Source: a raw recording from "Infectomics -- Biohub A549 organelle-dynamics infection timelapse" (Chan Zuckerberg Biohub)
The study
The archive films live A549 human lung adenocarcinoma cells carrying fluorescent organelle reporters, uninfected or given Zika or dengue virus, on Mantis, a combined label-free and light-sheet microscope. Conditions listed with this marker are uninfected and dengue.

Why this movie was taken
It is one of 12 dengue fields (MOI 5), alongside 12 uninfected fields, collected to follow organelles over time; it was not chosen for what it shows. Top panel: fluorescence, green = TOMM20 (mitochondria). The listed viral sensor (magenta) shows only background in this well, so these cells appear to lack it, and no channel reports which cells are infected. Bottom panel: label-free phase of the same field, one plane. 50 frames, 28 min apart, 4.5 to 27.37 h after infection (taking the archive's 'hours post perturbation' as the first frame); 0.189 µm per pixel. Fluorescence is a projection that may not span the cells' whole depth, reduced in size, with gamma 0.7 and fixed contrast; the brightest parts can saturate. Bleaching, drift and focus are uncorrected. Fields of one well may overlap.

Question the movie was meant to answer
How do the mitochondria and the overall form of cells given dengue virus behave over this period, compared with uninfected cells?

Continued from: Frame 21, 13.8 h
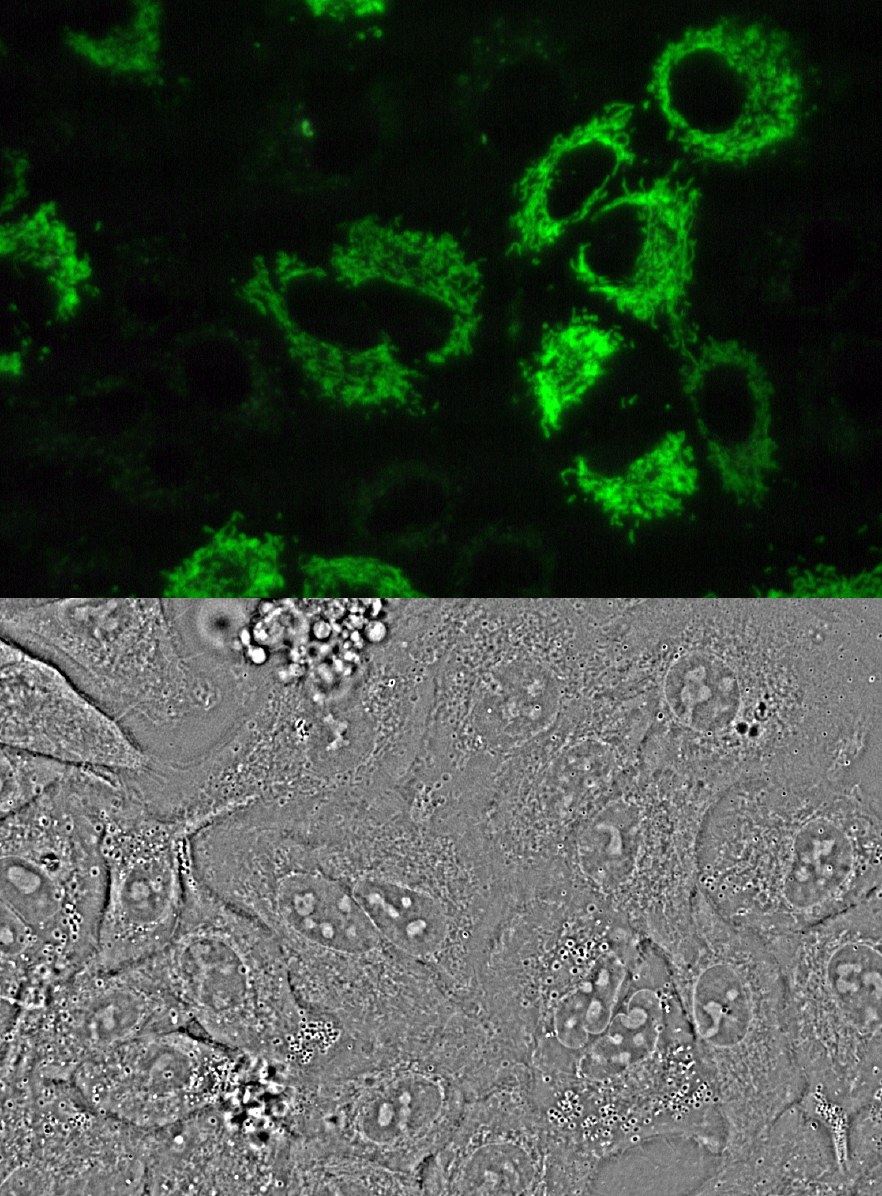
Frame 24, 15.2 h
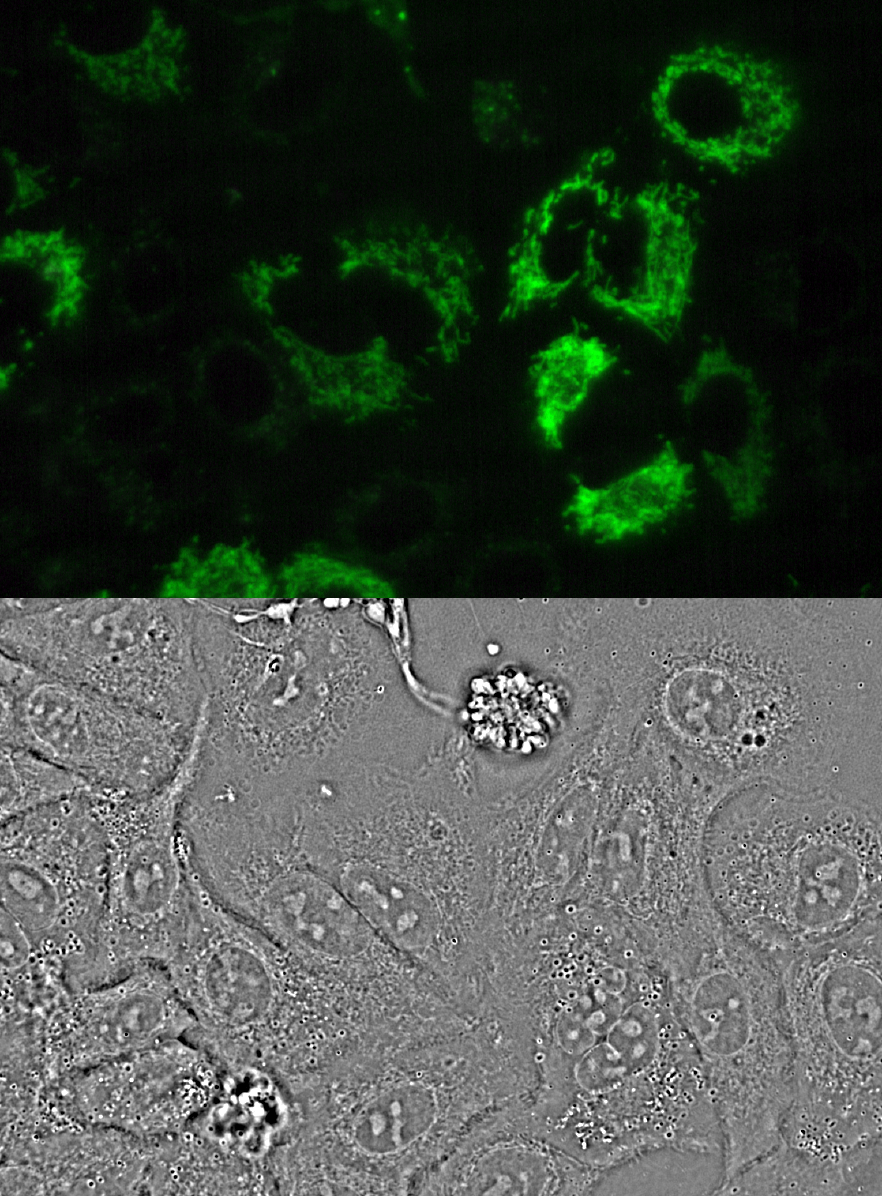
A second cell dies abruptly in this area: a weakly labelled cell, by position probably a daughter of the mitosis at 5.4 h. At 14.3 h it is still flat with an intact nucleus; by 14.8 h it is a cluster of blebs over fine retraction fibres, and by 15.2 h a compact body with only a faint, diffuse TOMM20 patch. Caspase-driven actomyosin contraction is likely. Thin, beaded strands now join it to the shrivelled remains of the upper-edge cell, whose failure to respread strengthens the case for death there. The two neighbours die about an hour apart, but neither infection nor a signal between them is shown.

The wedge-shaped cell rounds up at 14.3 h and is flat again with a nucleus by 14.8 h, so it was not simply losing adhesion; mitosis with a sister out of view is likely.

The second division's daughters keep tubules until 14.8 h, then their nuclear-edge strands look broken into short rods at 15.2 h. Fission or local stress could explain this, but the signal of many cells dips in this one frame, so slight defocus may hide connections.

The first division's daughters remain pressed, their nuclei touching and the upper one carrying a small rounded lobe at its outer end. Each keeps its own mitochondrial mass.

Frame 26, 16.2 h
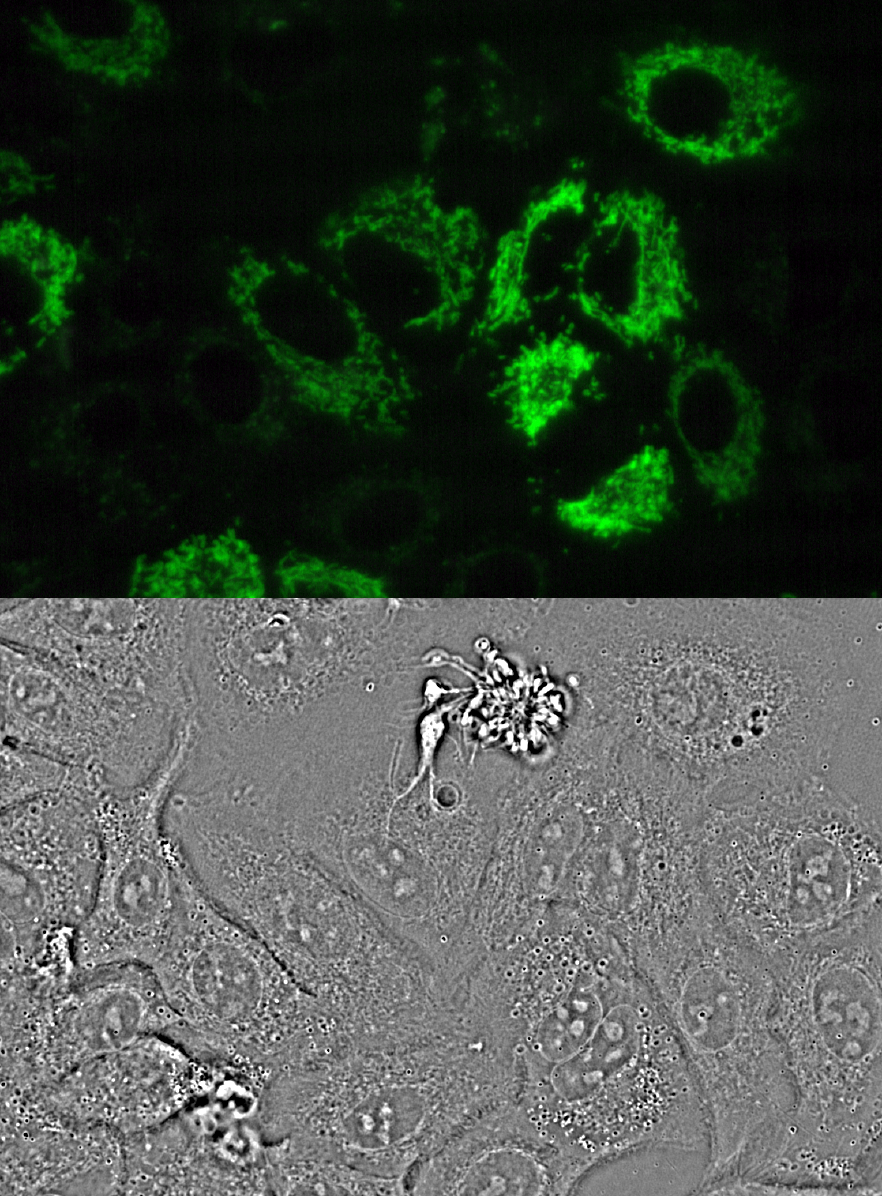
The second division's daughters show long mitochondria again, so the shortening at 15.2 h was not a lasting collapse. By 15.7 h curved tubules arch over both nuclei and seem to meet between the sisters; by 16.2 h that arch has opened, though one daughter keeps a long, straight tubule. Fusion and microtubule transport could do this within half an hour, but focus changes may exaggerate it. Proximity to the dying cell therefore had no lasting visible effect here.

In the first division's daughters, the upper nucleus loses its distinct small lobe, leaving two large nuclei pressed along a single line. Granules surround both, and the mitochondria remain in two opposed masses, probably around separate centrosomes. Two sister cells fit this best, although no membrane between them is resolved.

One paired interphase cell threads a beaded chain along its formerly bare nuclear edge, so that clearing was reversible. The upper dead remains shift and gather into one shrivelled cluster with little TOMM20 signal, fitting loose attachment. I still see no effect assignable to dengue.

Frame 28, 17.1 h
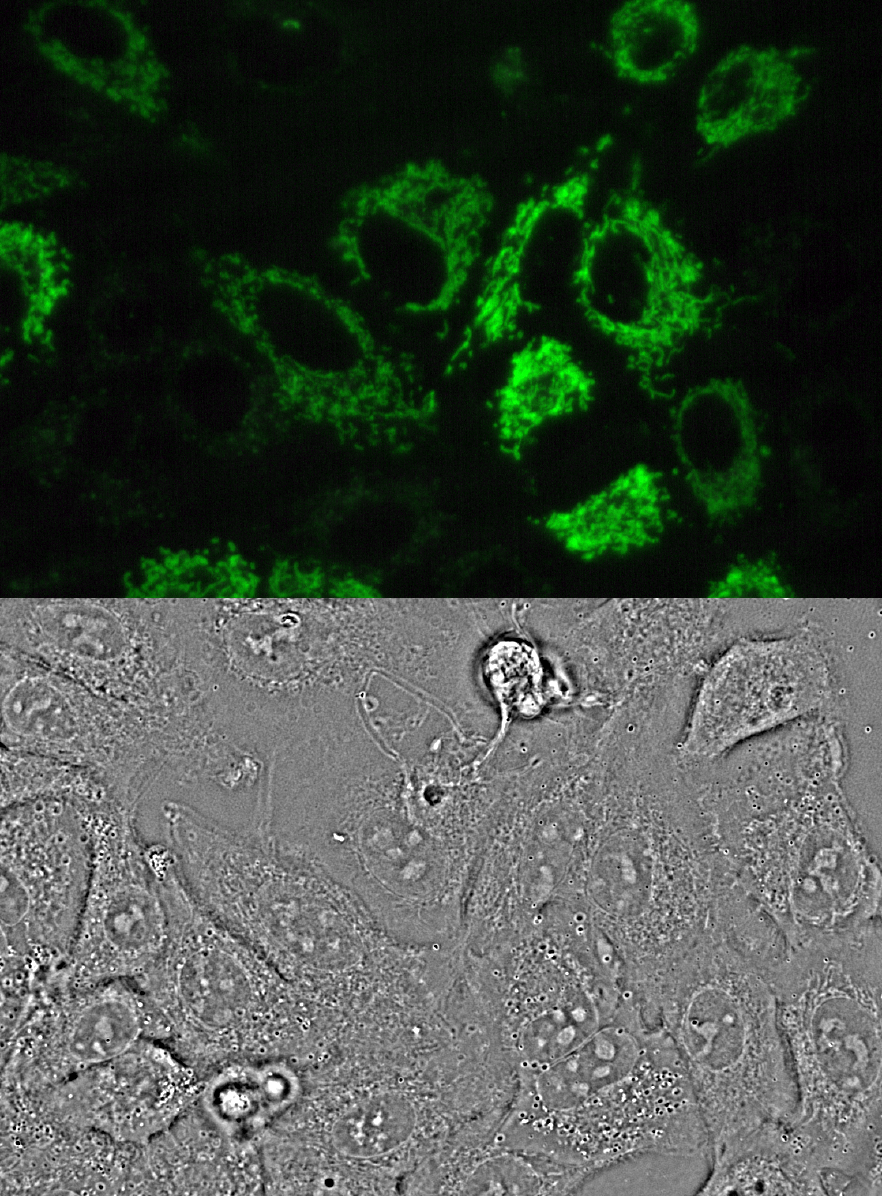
The bright cell at the sheet's upper border divides, a third well-labelled mitosis. It is flat with an intact nucleus at 16.2 h and a sphere filled with short TOMM20 rods by 16.6 h. By 17.1 h it has become two separate bodies, each with mitochondria around a dark centre. Chromosome segregation and furrowing therefore probably took less than half an hour. One daughter is still a thick-edged wedge while the other is already flatter, so re-adhesion is uneven. Another labelled cell, at the lower edge, is drawing in at 16.2 h, a sphere with short rods at 16.6 h and flattening by 17.1 h; it probably divides too, though partly out of view.

The second division's daughters keep rebuilding their networks: one aligns tubules along its stretched axis, while the other encloses its nucleus and sends long tubules outward, probably along microtubules. This strengthens the case for recovery.

The upper dead remains contract into a dense ball on tethers, with a faint, diffuse TOMM20 patch, and the older remains lower in the sheet round into two vesicles, perhaps swelling as membranes fail. The first division's daughters stay pressed together, each with its own mitochondrial mass. Mitosis continues, with no effect I can assign to dengue.

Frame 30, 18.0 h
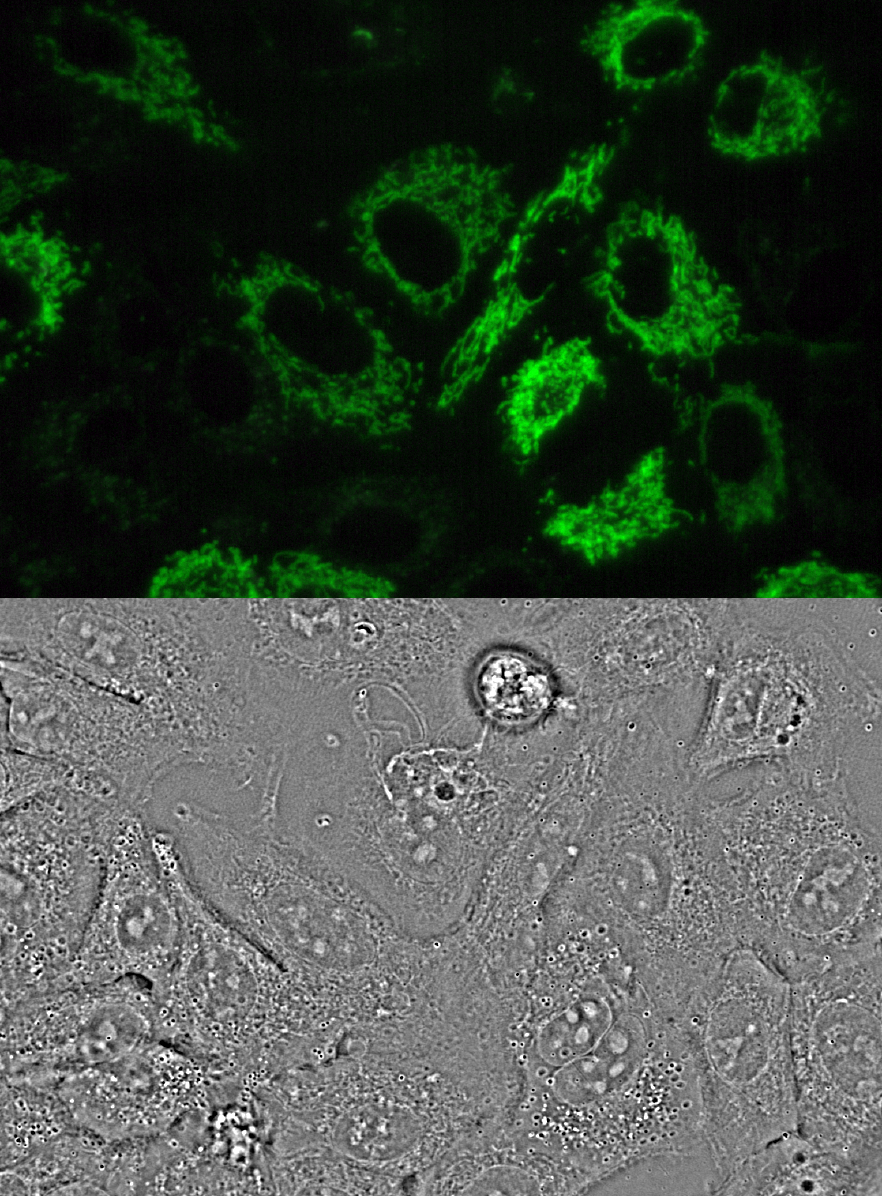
The third division's daughters finish respreading. The thick-edged wedge loses most of its raised margin between 17.1 and 18.0 h, and both daughters now enclose an open nuclear space in mitochondria. Uneven re-adhesion therefore only delayed one sister.

In the second division, the stretched daughter lines up long tubules beside its nucleus, consistent with microtubules aligned along the cell axis, while its sister shifts mitochondria to one nuclear side. One of the paired interphase cells closes its crescent into a ring, again showing that perinuclear clearing is reversible.

The oldest remains merge into one rounded body by 17.6 h, then collapse into a granular clump by 18.0 h. Membrane rupture, or secondary necrosis, would explain that loss of volume, though uptake by a neighbour is possible. The upper dead cell becomes a smoother, granular sphere, still tethered.

The first division's daughters keep their nuclei pressed along one sharp line, with granules around them and mitochondria in two opposed masses. Labelled networks remain largely tubular, with no assignable dengue effect.

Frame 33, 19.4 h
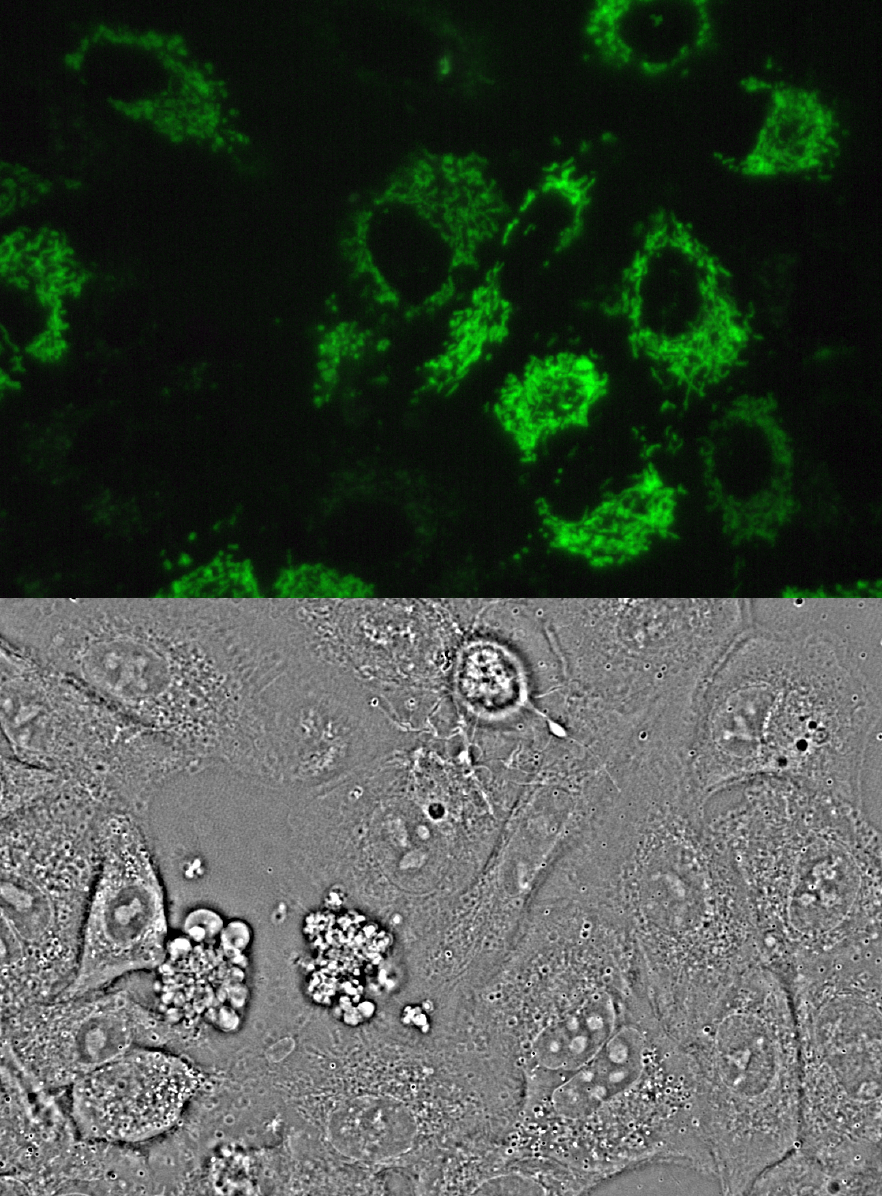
Two adjacent cells die about half an hour apart, the clearest loss of intact cells so far. The labelled one, probably one of the paired interphase cells, is flat with a tubular network around its nucleus at 18.0 h; by 18.5 h it is a cluster of blebs with scattered TOMM20 puncta. Its granular, weakly labelled neighbour is still flat then, but blebs by 19.0 h and loses its faint perinuclear TOMM20 signal. Caspase-driven actomyosin contraction is likely. The mitochondria were not visibly fragmented beforehand, so their breakup came with the collapse or just before it. Dengue, light stress or signals between neighbours could contribute; deaths alone cannot separate them.

Surviving cells keep recognisable networks. The stretched daughter's strand beside its nucleus thins and breaks, leaving mitochondria mostly at the two nuclear ends. Between the pressed daughters of the first division, a beaded strand nearly bridges the opposed masses at 19.0 h, then breaks into scattered pieces. Mitochondria from either cell lying along their common border would look the same, so this does not show a shared cytoplasm.

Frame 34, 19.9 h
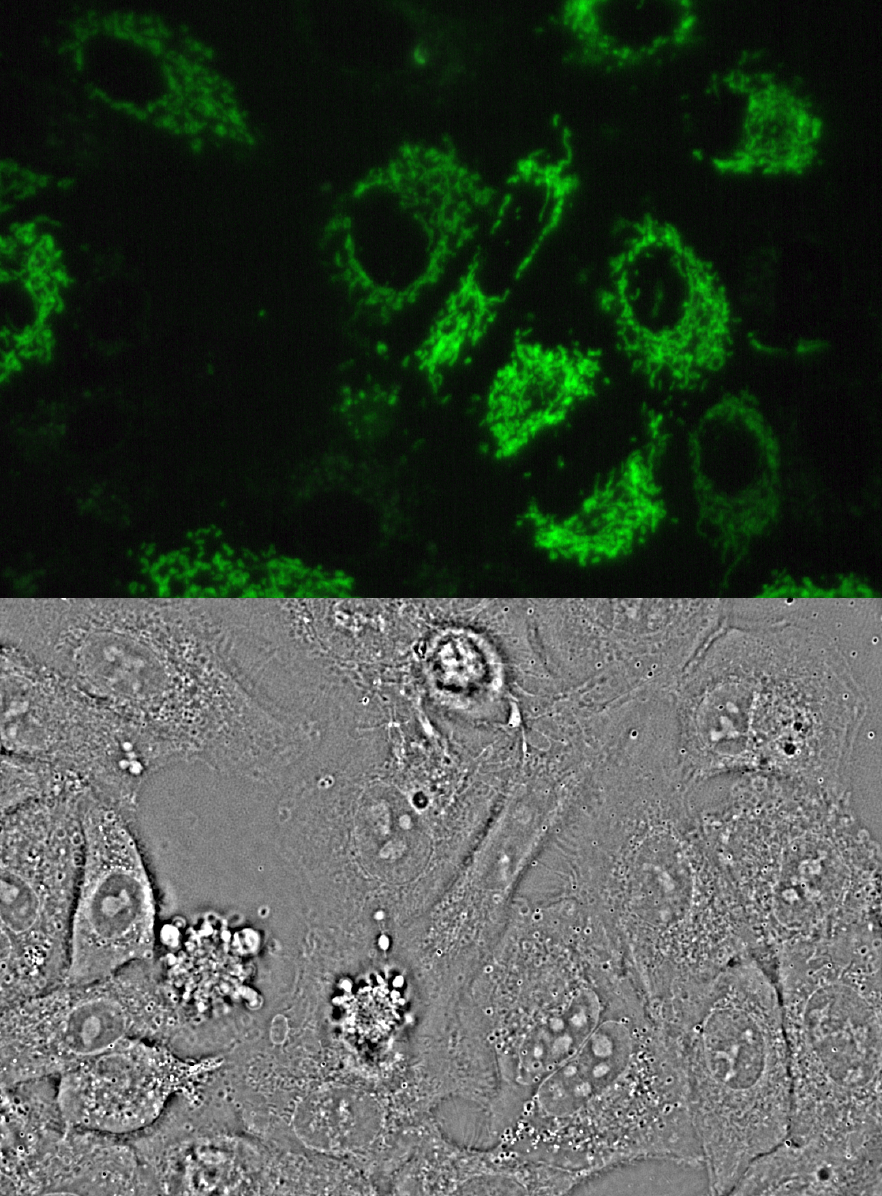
The stretched daughter of the second division re-forms a long mitochondrial strand along its nucleus, so the break at 19.4 h was temporary. From the cap at one nuclear end, a thin tubule now runs down the flank almost to the mass at the other end, while another reaches outward. Fusion with sliding along microtubules parallel to the cell axis probably explains both, though a small focus change could add apparent continuity. In the lower of the first division's pressed daughters, the scattered pieces beside the nucleus give way to an arm rising from its mass, but the two sisters' masses stay apart, as expected of two cells.

The two newly dead cells do not recover. Both shrink, and the labelled one keeps only scattered TOMM20 puncta over a diffuse haze, fitting disintegration of the network, although rounding also blurs it. Beside them, a granular cell pulls in and leaves spiky retraction fibres; mitosis, migration or early death are all possible. Surviving labelled cells remain tubular, with no assignable dengue effect.

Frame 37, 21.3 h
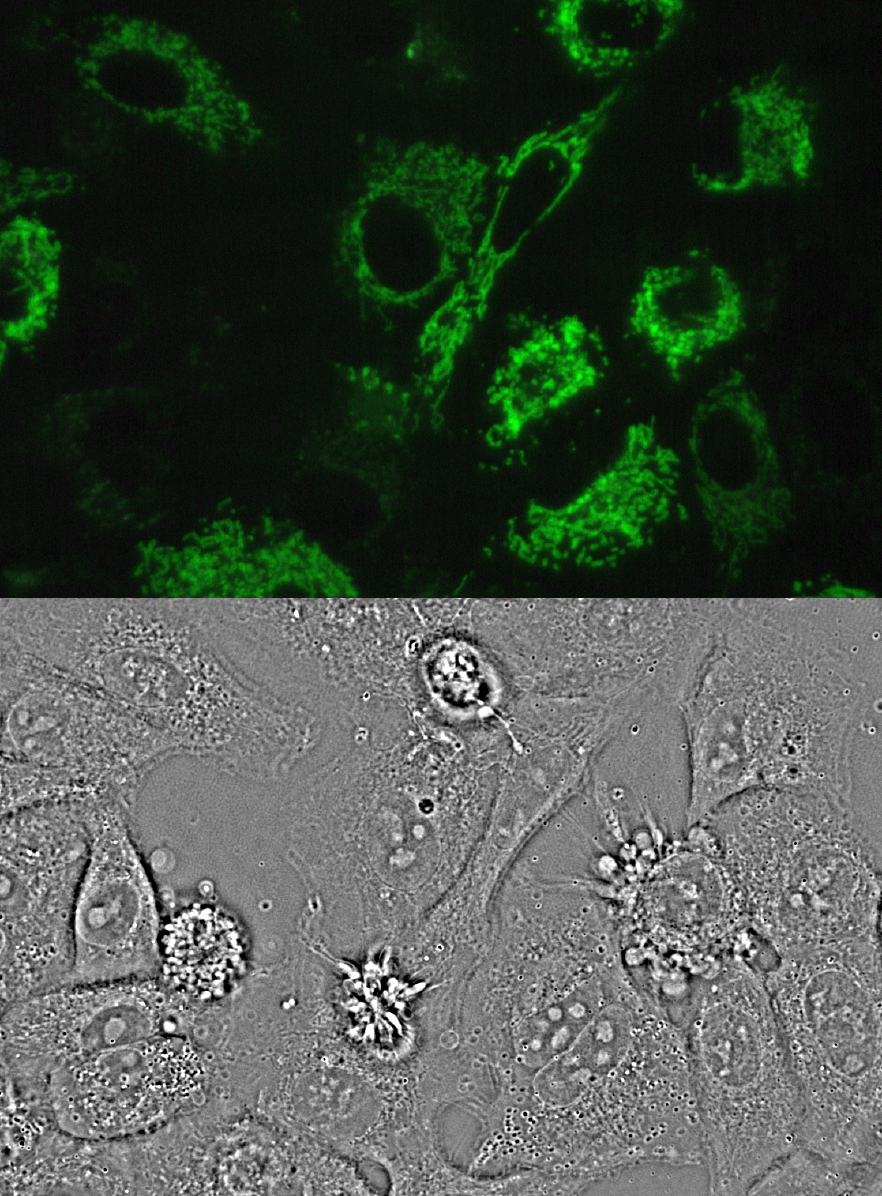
A further labelled cell, the second division's other daughter, begins to collapse. It is still flat at 20.8 h, with mitochondria trailing toward its lower neighbours. By 21.3 h it has pulled in, with blebs and retraction fibres at its margins. The trailing mitochondria are gone and the TOMM20 ring has shrunk around the nucleus, its pieces already shorter and more beaded, so contraction and mitochondrial shortening appear in the same interval. A nuclear outline persists by phase, unlike in the earlier rounded mitotic cells, so early apoptosis driven by actomyosin contraction is likelier, though recovery remains possible.

The stretched daughter, its sister, instead extends its network. Its flank strand recedes at 20.4 h, then tubules build along both nuclear sides, link the two end masses and enter the drawn-out tip, probably by fusion and microtubule transport.

In the first division's pressed daughters the arm withdraws, and both masses look more like separate rods, with small loops at their edges. Sharp tubules nearby argue against defocus alone; mild fission or stress is possible, without a link to dengue. The spiky granular cell respreads, so that contraction was not death.

